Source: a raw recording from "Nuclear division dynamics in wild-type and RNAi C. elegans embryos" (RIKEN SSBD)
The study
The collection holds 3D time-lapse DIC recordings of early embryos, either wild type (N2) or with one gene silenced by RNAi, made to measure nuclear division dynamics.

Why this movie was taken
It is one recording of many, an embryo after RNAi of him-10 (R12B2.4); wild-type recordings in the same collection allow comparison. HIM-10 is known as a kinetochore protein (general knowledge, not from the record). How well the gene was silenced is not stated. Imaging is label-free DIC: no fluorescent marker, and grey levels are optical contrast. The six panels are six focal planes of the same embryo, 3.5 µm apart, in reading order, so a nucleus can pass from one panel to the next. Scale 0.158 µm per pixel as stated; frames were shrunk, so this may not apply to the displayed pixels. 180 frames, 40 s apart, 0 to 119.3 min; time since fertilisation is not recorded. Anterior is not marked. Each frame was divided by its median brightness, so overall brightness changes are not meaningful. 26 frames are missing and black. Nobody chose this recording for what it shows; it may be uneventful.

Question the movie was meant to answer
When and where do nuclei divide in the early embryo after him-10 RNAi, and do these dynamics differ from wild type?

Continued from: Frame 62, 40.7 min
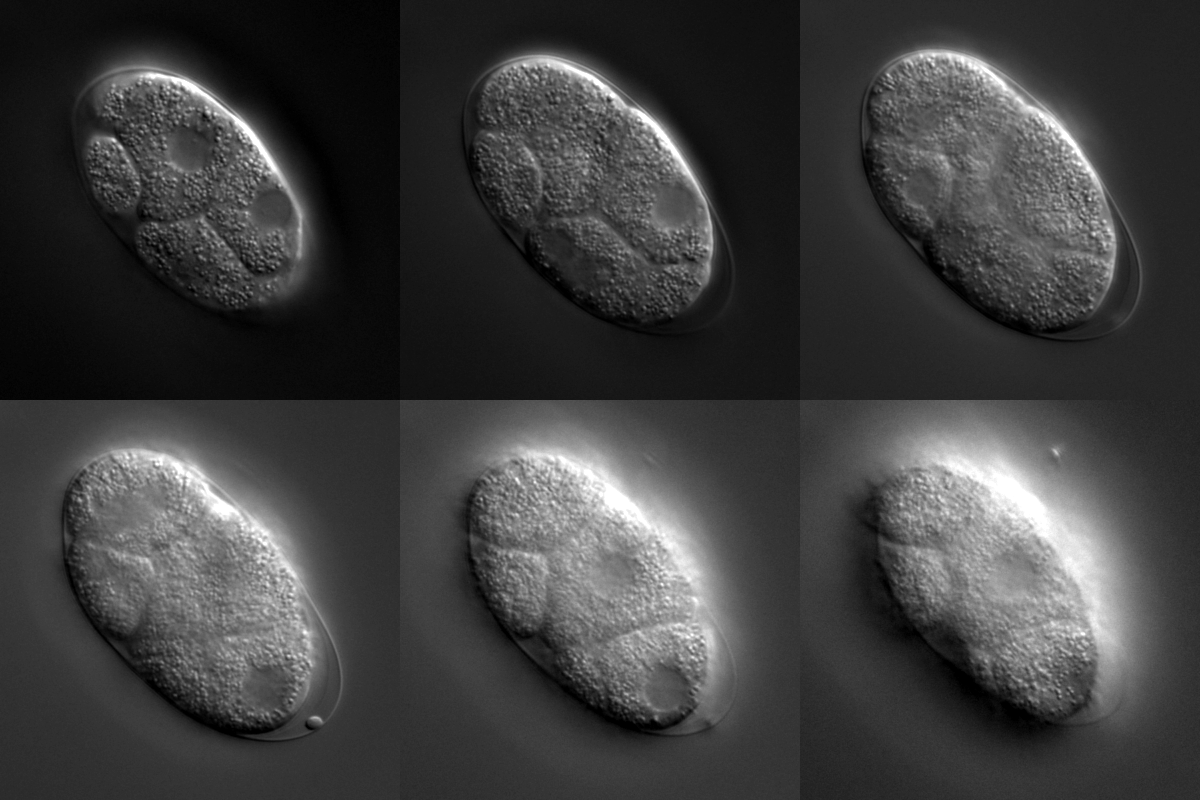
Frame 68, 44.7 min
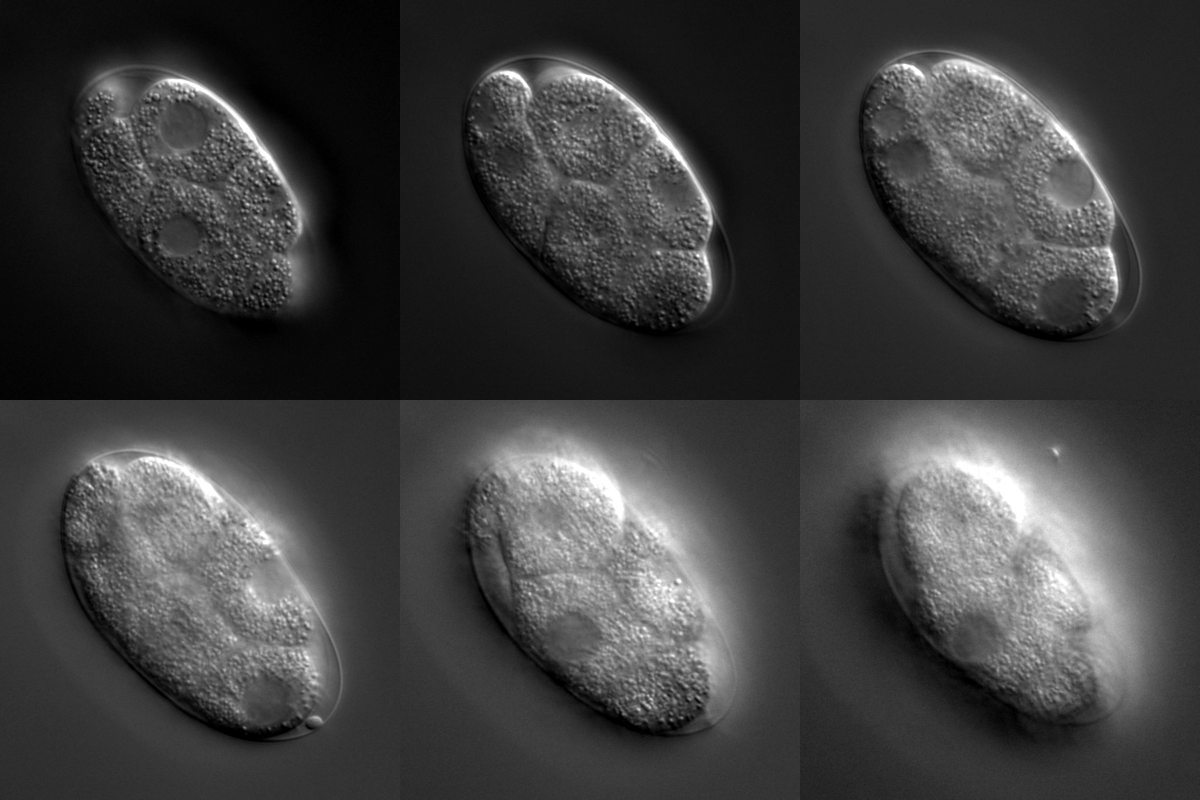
The embryo reaches eight cells as P2, last in the order, divides unequally. At 41.3 min P2 shows no furrow, but by 42.7 min a deep cleft has cut off a small cell, probably P3, from a larger rounded one, probably C. P3 sits beside E on the ventral-posterior side and C lies dorsally. This matches wild type, where P2's polarity reverses so that the germline daughter is born next to E.

As C rounds up, the ABp daughter at that face ends up further anterior, as its nucleus shows, so the cells are probably repacking against the shell. The ABa daughters also bulge apart along their shared border.

E and MS now have distinct nuclei, and a small one, probably P3's, is visible by 44.7 min; C's is not yet clear. The four AB nuclei are large and intact, so their next mitosis has not begun. Cell order and arrangement still look normal, with no extra nuclei evident, giving no clear him-10 effect.

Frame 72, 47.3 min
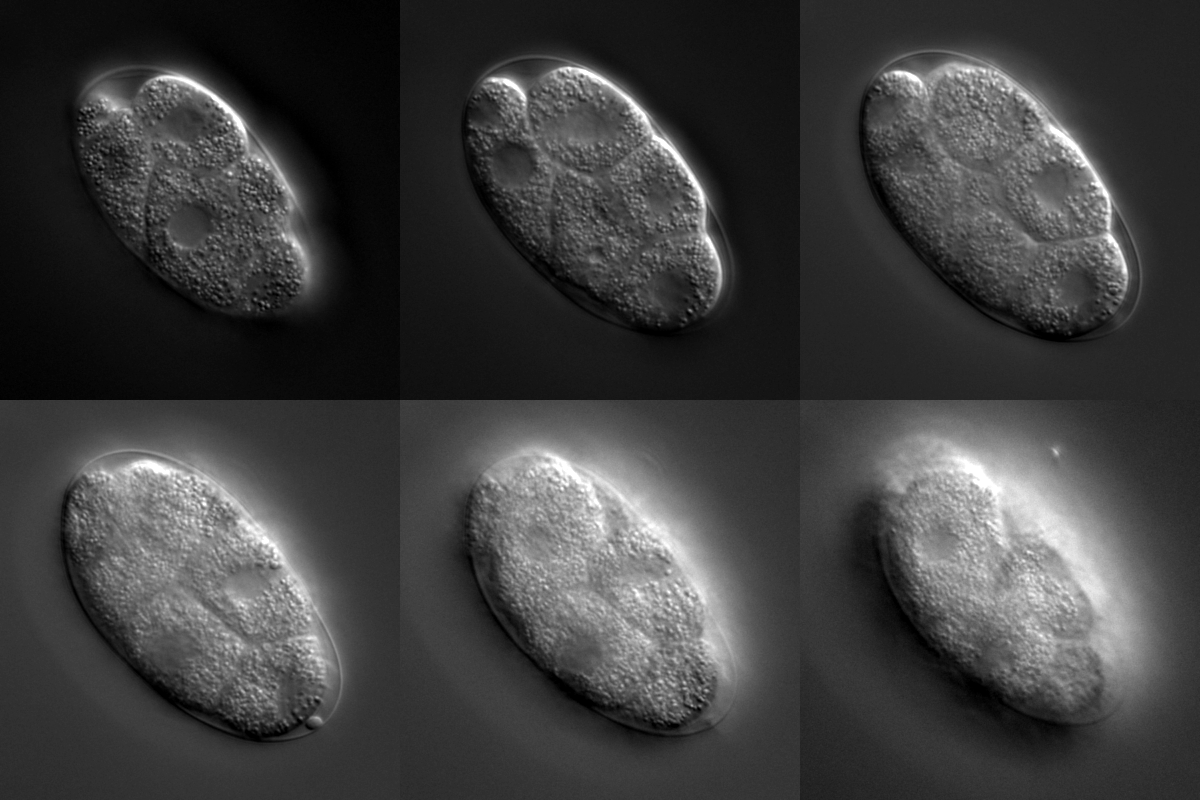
The AB lineage is entering its next mitosis while the posterior cells remain in interphase. The more posterior AB-derived cell, next to C, leads: its large round nucleus loses its outline from 46.7 min, and by 47.3 min a broad oval pale zone lies across the cell, probably a forming spindle. The AB nuclei on the dorsal flank and at the anterior pole become smaller and softer-edged, as expected when the envelope is failing, and another at the opposite face fades, though it may partly be leaving focus. No new furrow is seen.

C now shows a nucleus, faint at 46.0 min and clearer by 47.3 min, so it has re-formed after P2's division. E's nucleus stays round and distinct, as does one beside it that is probably MS.

The AB lineage lost nuclear outlines at about 18.7, 33 and now 47 min. A wild-type embryo of this collection, whose first furrow came at the same time, does so at about 18.7, 32 and 46 min. Any him-10 effect on chromosome attachment has therefore not delayed this lineage by more than about a minute so far, and one embryo against one cannot tell that from ordinary variation.

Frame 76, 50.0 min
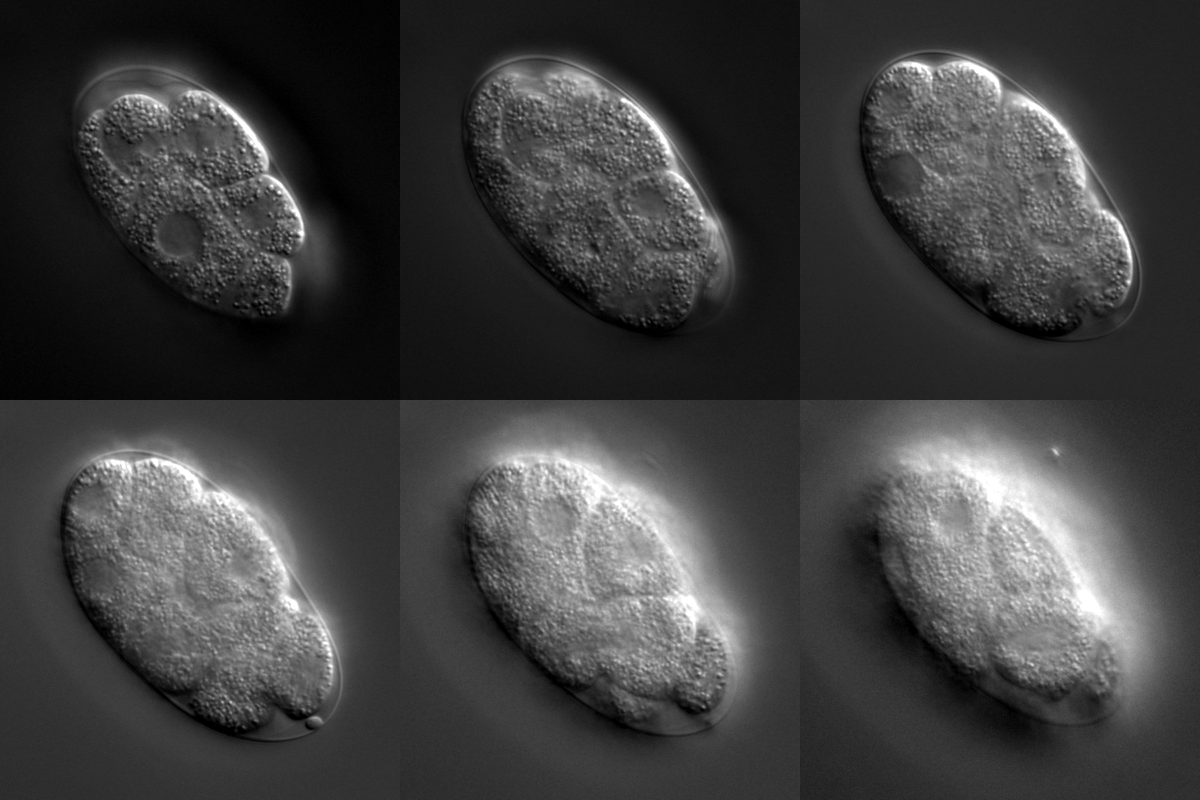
The AB lineage passes through anaphase into its next round of cytokinesis. The posterior AB-derived cell leads: its broad oval spindle zone persists through 48.7 min, the cell is stretched across the posterior end by 49.3 min, and a cleft splits its outer edge into two lobes by 50.0 min. An indentation also opens at the anterior pole, beginning around 49.3 min and deepening, so cells at both ends are furrowing less than a minute apart. At the opposite face, another cell is rounded around an oval pale zone and is probably still in mitosis; the flank cell's stage is unclear.

As the posterior cell elongates, P3 and E move about one focal plane deeper, probably displaced within the confining shell. The nuclei of E, probable MS and C remain intact, so these cells wait, as expected at this stage.

About 2–2.5 min separates loss of the nuclear outline from elongation, again no sign of poles separating too early. In a wild-type embryo of this collection the corresponding cells furrow 1–2 min sooner, a small difference. Most daughter nuclei have yet to re-form, so segregation cannot be judged.

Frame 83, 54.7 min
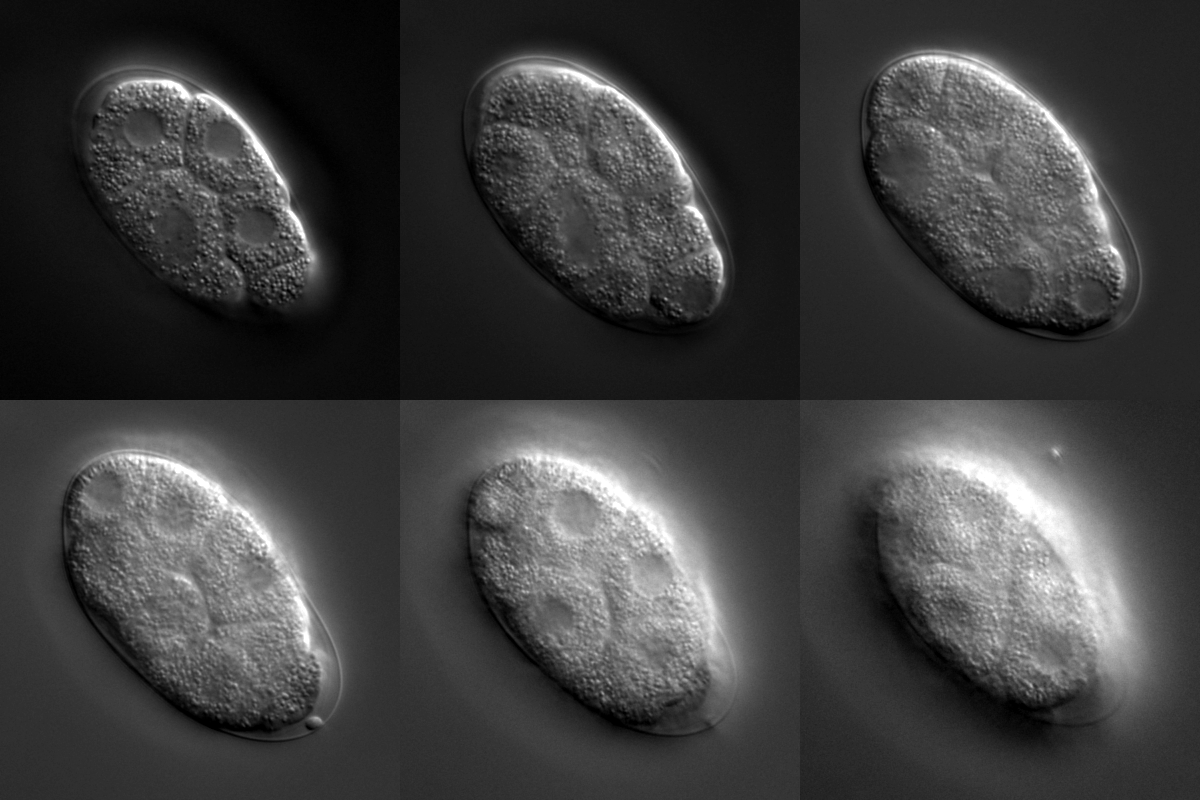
The embryo approaches its 12-cell stage: AB-derived daughters rebuild nuclei as the next lineage enters mitosis. The posterior AB cell completes its cleft. Its two daughters have faint nuclei at 51.3–52.0 min and crisp, similarly sized ones by 54.0 min. The anterior pair also shows one nucleus on each side of its border by 54.7 min, and a flank nucleus has sharpened. At the opposite face, the rounded mitotic cell is replaced by flatter borders and several pale nuclei, so it has probably divided, though focus there is poor.

The large ventral cell that is probably MS keeps a crisp round nucleus to 52.7 min. The nucleus then softens and, by 54.7 min, is an irregular pale zone, as expected when the envelope fails. E's probable nucleus, farther back, is enlarged but still outlined, and so is C's at the dorsal posterior. In wild type, MS likewise precedes E.

An anterior cell leaves the deeper planes and settles into a gap at the near face, suggesting repacking after division. Single nuclei in the clearest daughters give no sign of gross missegregation.

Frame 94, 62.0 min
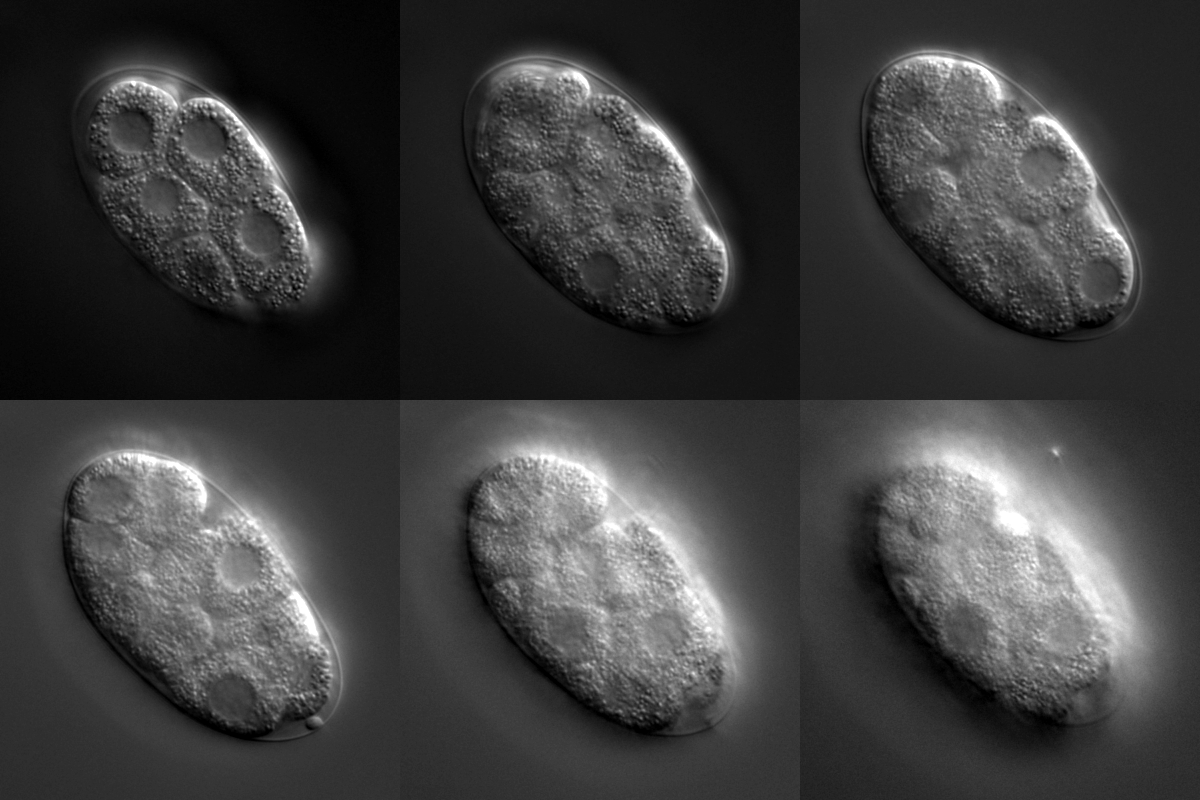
MS, E and then C take their turns in mitosis, in the wild-type order, while most AB-derived cells stay in interphase. MS's pale spindle zone lengthens by 56.0 min, a notch opens in its ventral edge at 56.7 min, and a border separates a posterior from an anterior daughter by about 57.3–58 min. E follows within about two minutes: its enlarged nucleus becomes an oval pale zone at 56.0 min and a long one at 56.7 min, and it is split along the embryo's length by 58.7 min. By 60–62 min single round nuclei mark all four daughters, at different depths, with the two E daughters lying behind the MS pair. The small P3 nucleus stays intact at the posterior tip.

C, on the dorsal posterior side at the far face, carries the largest nucleus until about 58 min. It fades by 58.7–59.3 min, and from 60.7 min the cell rounds up and bulges, leaving a deep groove between it and the dorsal AB cells. C is therefore in mitosis, but its daughters are not yet distinct.

Each lineage thus keeps its own clock: E divides about 16–18 min after its birth near 40 min. AB nuclei are large and intact. One nucleus per daughter of MS and E again gives no sign of gross missegregation.

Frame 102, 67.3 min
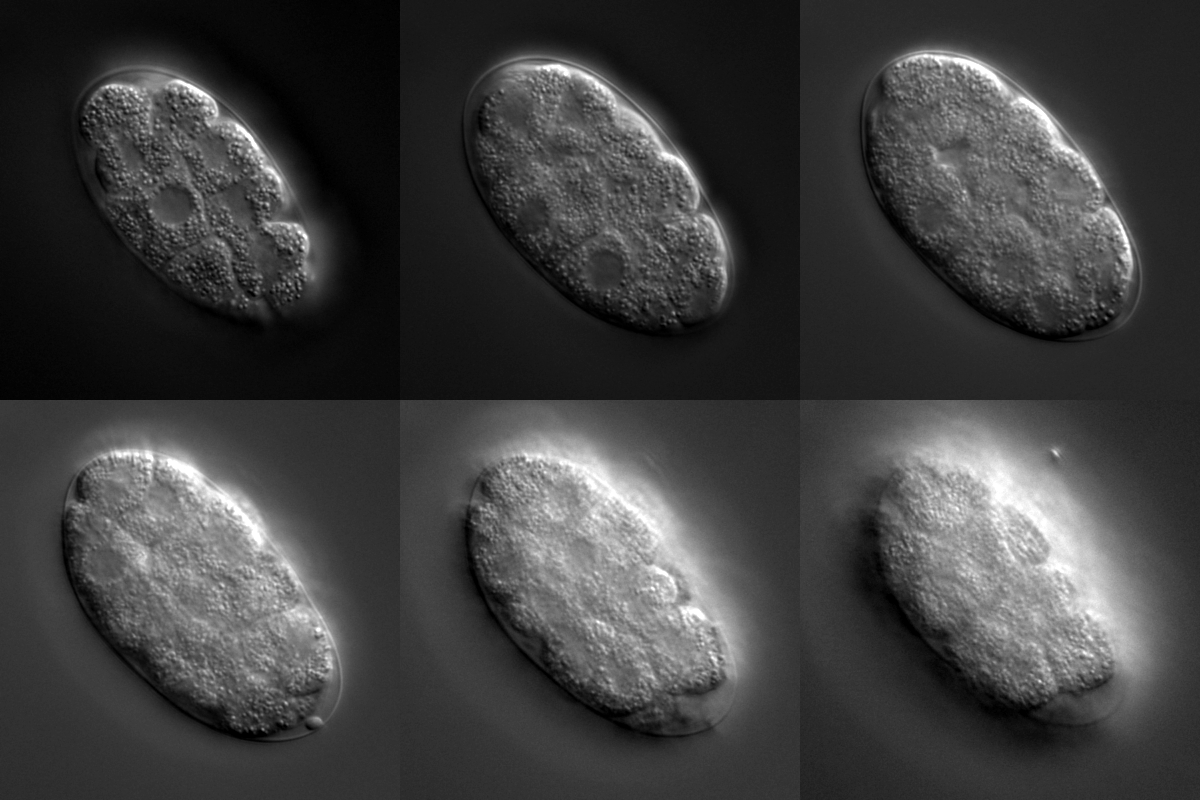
The AB lineage enters its next mitotic wave, so several cells divide within minutes of one another. The near-face posterior AB pair still has crisp nuclei at 64.0 min. The dorsal-flank nucleus softens and loses its outline by about 65.3 min, while a near-face flank nucleus becomes an elongated pale zone. By 66.6 min a notch cuts into the dorsal flank, the posterior pair has lost its clear nuclei, and two nuclei near the anterior pole, still visible at 66.0 min, have gone too. By 67.3 min clefts scallop the dorsal edge into smaller lobes, indicating cytokinesis, though some cells are probably still in mitosis.

The round ventral nuclei of the MS and E daughters persist through the wave, showing that lineage clocks remain separate. At the posterior tip, P3's nucleus loses its outline by 65.3 min and a border appears there at 66.0 min. P3 has probably divided, about 23 min after its birth, although the neighbouring C division could also supply this border.

A sharp-edged cavity is visible by about 65 min between the E daughters and the cells above them. It is probably the small blastocoel.

This wave comes about 18 min after the last. In a wild-type embryo of this collection the same interval is about 17–18 min, so it is not evidence of a him-10 delay. Daughter nuclei are too unclear to judge segregation.

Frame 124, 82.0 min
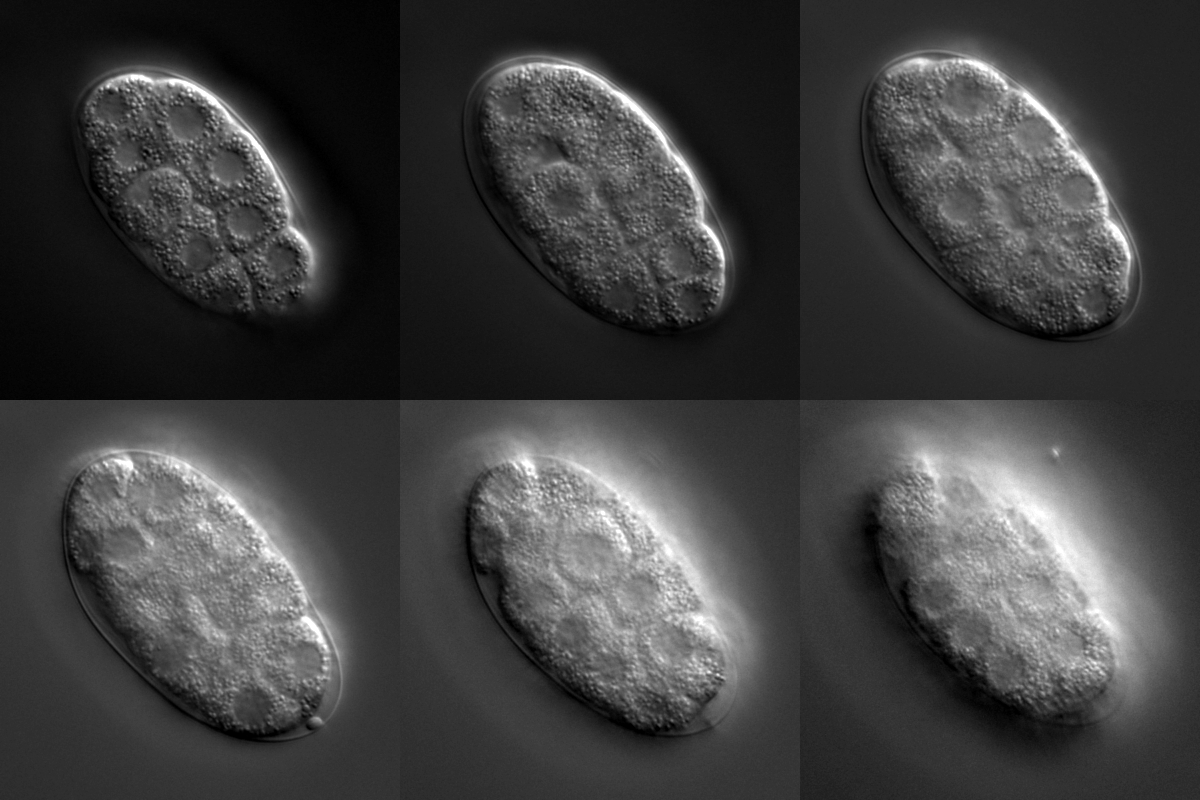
The AB lineage finishes its mitotic wave and returns to interphase, then the MS daughters take their turn. Along the dorsal flank, AB nuclei reappear by 70.0 min and are crisp by 74.6 min, smaller than before, as expected when cells divide without growing. Nuclei also return to the anterior cells by about 72 min. All stay intact at 82.0 min.

The two MS nuclei that sat out the AB wave are still outlined at 72.0 min. By 77.3 min the nearer, more posterior cell holds a long pale spindle zone, and by 78.7 min it has cleft into two; the more anterior nucleus is no longer clear. By 82.0 min separate nuclei occupy this region, so both have probably divided, about 20 min after MS did.

The E daughters do not divide. The one that can be followed best keeps a crisp round nucleus, which moves from beside the ventral shell toward the embryo's middle: from about 0.55 of the half-width off the long axis at 68.7 min to about 0.3 at 80.0 min. This is probably the start of gastrulation. In wild type the two gut precursors delay division, and their cortical actomyosin starts contracting minutes after the MS daughters furrow (PMC10081768).

At the dorsal posterior, far face, a nucleus becomes very large by 82.0 min, probably in a C daughter nearing mitosis. Lineage timing still looks orderly, with no evident extra nuclei.

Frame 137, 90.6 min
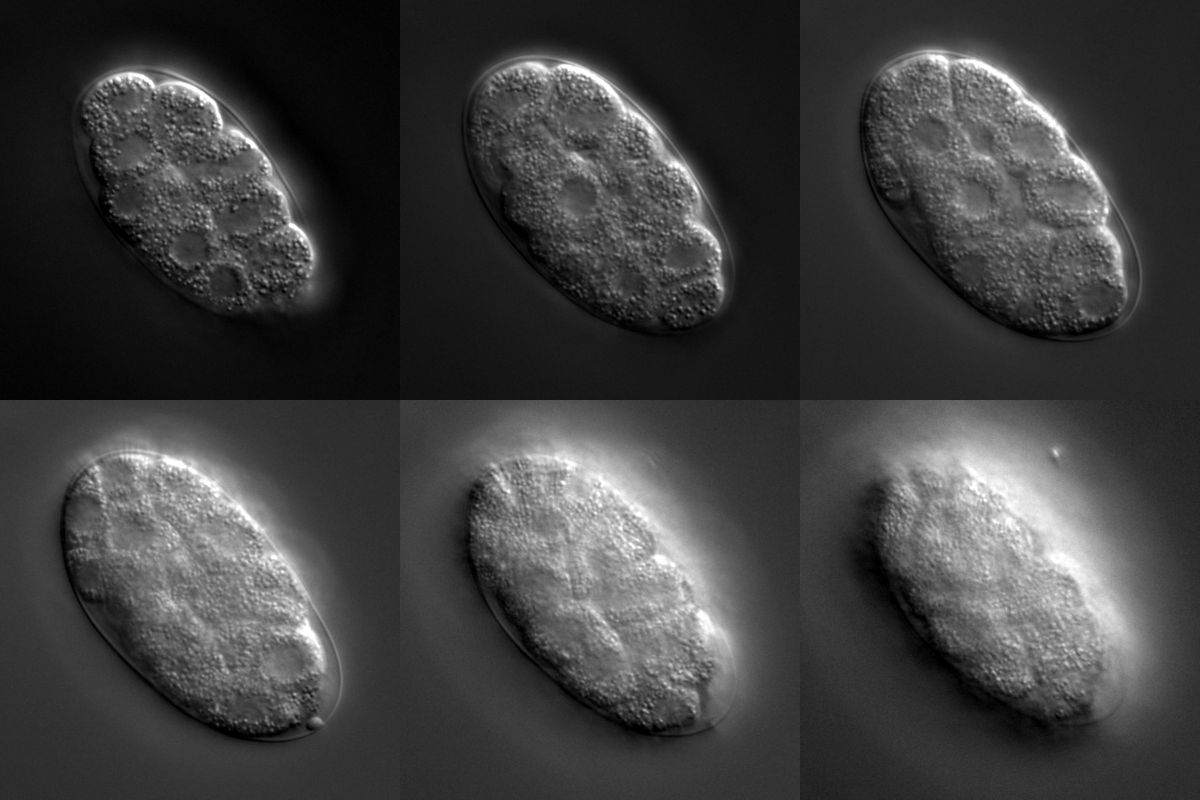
The gut precursors sink inward as the AB lineage starts another mitotic wave. The followed E daughter keeps a crisp round nucleus near the embryo's centre, and a second persistent nucleus behind it, deeper, is probably its sister. Above the first, a rounded cell cap reaches the near ventral face between MS descendants at 82–84 min, narrows through 88 min and has almost gone by 90.6 min, while the nucleus stays deep. This fits ingression by apical constriction with neighbours closing over the surface; DIC does not report myosin, and MS-derived membranes overlap the cap, so the mechanism is inferred. A wild-type embryo of this collection also has two large interior nuclei at about 90 min.

At the dorsal posterior, the very large nucleus loses its outline by 83.3–84.0 min and a border crosses its place at 85.3 min, so a probable C daughter has divided. Along the dorsal flank, AB nuclei enlarge into ovals by 86.6–88.0 min, then become diffuse, elongated zones by 90.6 min as the cells bulge apart. This suggests envelope breakdown and mitotic rounding, with completed cytokinesis not yet clear.

The AB wave comes about 24 min after the last, and about 3–4 min later than in the wild-type embryo; temperature or normal variation could account for that. Gross missegregation is still not evident.

